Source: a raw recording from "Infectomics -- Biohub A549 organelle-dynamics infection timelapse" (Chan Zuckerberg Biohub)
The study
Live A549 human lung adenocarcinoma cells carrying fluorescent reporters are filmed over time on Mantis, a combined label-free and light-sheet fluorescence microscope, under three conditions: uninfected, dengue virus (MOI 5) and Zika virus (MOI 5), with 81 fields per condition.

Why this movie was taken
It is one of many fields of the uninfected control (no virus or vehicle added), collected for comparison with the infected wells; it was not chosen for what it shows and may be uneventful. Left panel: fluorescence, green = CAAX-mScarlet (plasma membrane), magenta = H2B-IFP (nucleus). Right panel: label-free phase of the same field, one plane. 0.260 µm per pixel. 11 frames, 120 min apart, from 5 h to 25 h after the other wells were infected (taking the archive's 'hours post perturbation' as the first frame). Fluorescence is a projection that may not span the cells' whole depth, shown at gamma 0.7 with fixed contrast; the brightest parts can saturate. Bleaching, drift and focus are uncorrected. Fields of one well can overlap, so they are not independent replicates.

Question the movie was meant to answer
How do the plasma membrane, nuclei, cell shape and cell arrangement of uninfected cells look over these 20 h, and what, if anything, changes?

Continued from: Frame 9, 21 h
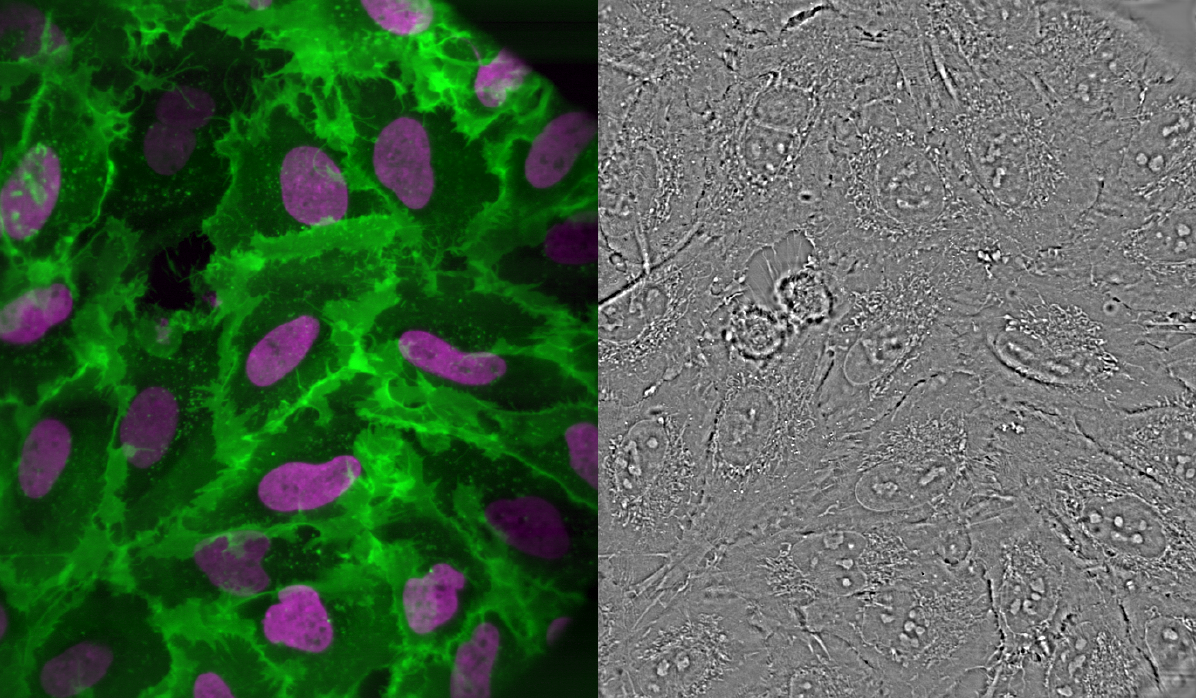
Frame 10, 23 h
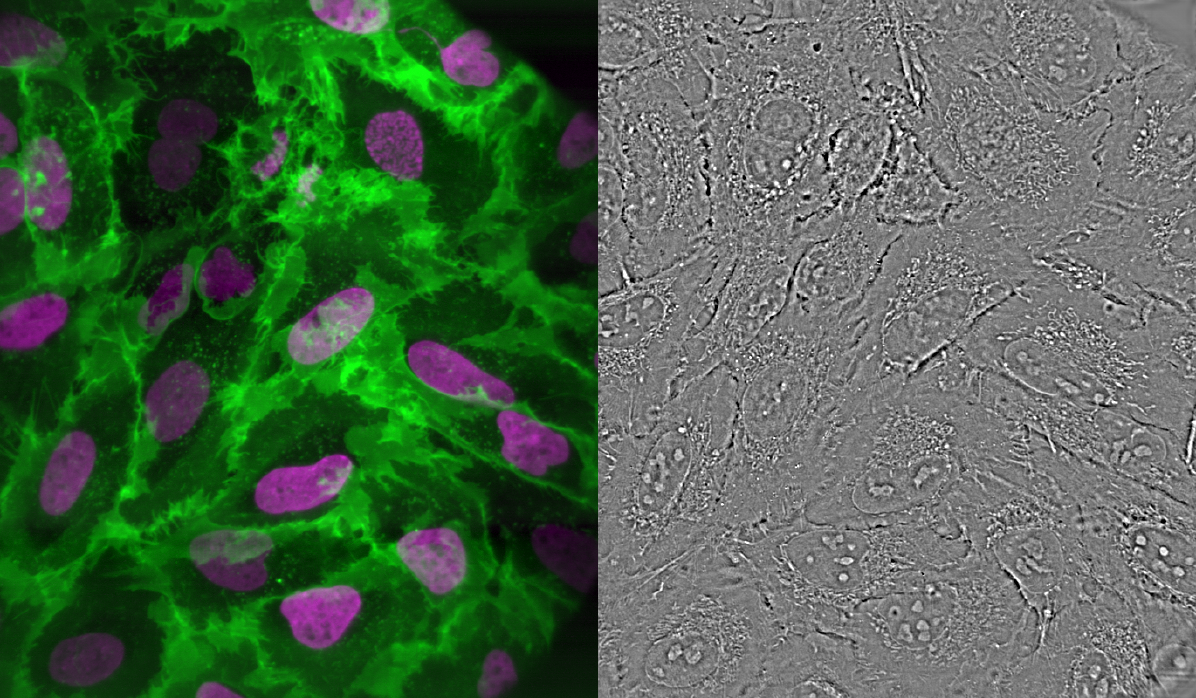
The dim cell's division is now confirmed: its two rounded bodies have flattened into neighbouring daughters with larger, H2B-rich nuclei, excluding the apoptosis alternative. One nucleus is still lobed, probably because its envelope is still expanding around decondensing chromatin. Curved CAAX-rich borders surround the daughters, and their respreading has closed the gap above them.

Another cell, just below and right of the paired nuclei, has probably divided within these two hours. Its large oval nucleus has given way to two small, narrow H2B masses in adjoining cells with thick phase borders, suggesting telophase or very early G1. Its right-hand neighbour's nucleus has become coarsely mottled, with less distinct nucleoli in phase, and may be entering prophase.

Elsewhere, the right-hand nucleus that was two-lobed at 11 h and bent at 21 h has straightened, so its deformation is reversible. The lobed lower-right nucleus has rounded out, as expected of a daughter re-expanding in G1. The H2B strand still nearly links the upper-right sisters, so this bridge has lasted at least four hours. CAAX-rich membrane newly covers the central nucleus, while a nucleus has moved inward from the right edge. The upper-left pair stays together.

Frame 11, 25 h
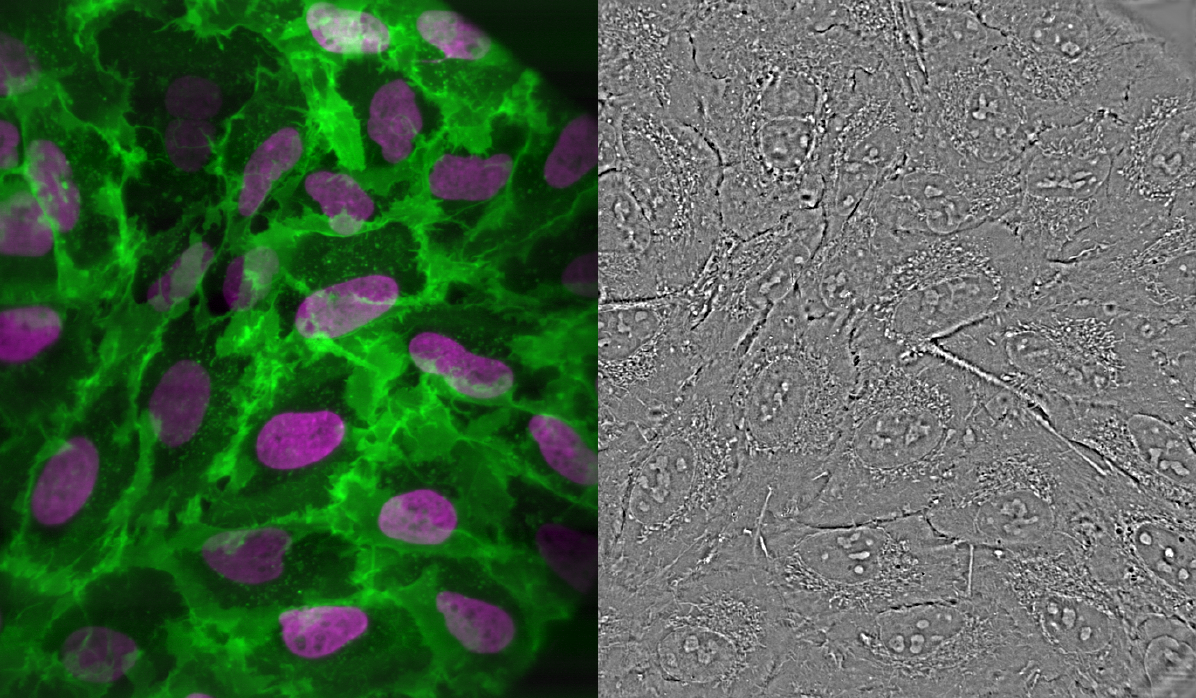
The last two divisions have finished, and the layer ends as a nearly continuous sheet. The coarsely mottled nucleus at 23 h has been replaced by two separate nuclei of similar H2B level with nucleoli visible in phase. This strongly supports prophase then, with mitosis falling between frames. Beside them, the two narrow H2B masses have expanded into full nuclei as their cells flattened and lost their thick phase borders, confirming mitotic exit. CAAX-rich seams now separate these four cells. The dim cell's lobed daughter nucleus has become a smoother oval, partly crossed by membrane, consistent with envelope re-expansion.

The upper-right bridge has probably broken: its H2B strand still hangs from one sister as a tail, but no longer visibly reaches the other. Crawling continues: one nucleus moved inward from the bottom edge, and the straightened right-hand nucleus has bent again, so its shape fluctuates. The upper-left pair never separated or divided, making binucleation likely.

Without virus, these cells filled space by migration, overlap and about seven probable divisions, all apparent from 17 h on, with no fragmented nuclei evident in the sampled frames.

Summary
A549 cells fill space by pushing out actin-driven lamellae, moving their bodies and nuclei afterwards, and dividing. CAAX-mScarlet shows the edges and contacts, and H2B-IFP the chromatin. At 5 h large cell-free gaps took up about a fifth of the patchy sheet. From 7 to 13 h cells crawled, ruffled and met, cutting these gaps to about 5% at 11 h and about 1% at 13 h while small ones opened; smooth concave rims suggest contractile tension. By 15 h the central and lower gaps were mostly sealed, with cells sliding past and overlapping one another. Division then became apparent, with about seven probable daughter pairs: three by 17 h, two at 21 h (one of them the dim single-nucleus cell, rounded into two bodies that respread by 23 h), and one each at 23 and 25 h. Metaphase or anaphase was never caught. By 25 h the sheet was nearly continuous, with visible nuclei, including partial ones, up from about 20 to 30. Immigration contributed to that rise, so it is not a growth rate.

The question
The movie answers clearly for appearance and arrangement in this field, but only partly for mechanism. Uninfected cells kept mostly smooth, oval nuclei with nucleoli, CAAX-rich borders and intracellular puncta. They changed from a gapped patch (5 h) through partial closure (11 h) to a crowded, nearly continuous sheet (15 and 25 h). Temporary rounding, notched nuclei, gaps reopened by division (21 h), a binucleate cell and an H2B strand between nuclei also occurred without virus, so none alone indicates infection. No fragmented nuclei were evident. Two-hour sampling missed most of mitosis, cells crossed the field edges, and one field cannot set rates for the condition or show a viral difference.

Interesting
1. The weakly labelled upper-left pair of nuclei stayed together for 20 h without dividing. It is probably one binucleate cell, the one that spread the fan at 5 h, and perhaps arrested; another uninfected field of the same well holds a similar pair. Binucleation: fairly sure; origin (failed cytokinesis or fusion) and arrest: unknown. Test with membrane z-stacks, DNA content, p21 staining and longer tracking.

2. Two H2B-bright nuclei that appeared pressed together at the upper right edge at 17 h were joined by a thin H2B strand at 19 h, stretched over about 15 µm at 21 and 23 h; by 25 h it was a tail on one nucleus. This is probably a chromatin bridge between sisters that later broke. Strand: sure; bridge: fairly sure; breakage: moderately sure, as it could have thinned or left the projected depth. Test with minute-scale H2B imaging, lamin or BAF labelling and γH2AX staining.

3. One interphase nucleus deformed reversibly: two-lobed at 11 h, knobbed at 13 h, oval at 15 h, bent at 21 h, straighter at 23 h and bent again at 25 h. This suggests a compliant nucleus under cytoskeletal force. Reversibility: fairly sure; cause: a guess. Test with minute-scale imaging of lamin and actin, and myosin inhibition.

4. Sharp-edged CAAX patches crossed nuclei and later left, suggesting neighbours crawl over or under each other with weak contact inhibition. Moderately sure; a cell's own dorsal ruffles could look similar in projection. Test with two-colour CAAX mosaics, z-resolved imaging and E-cadherin staining.

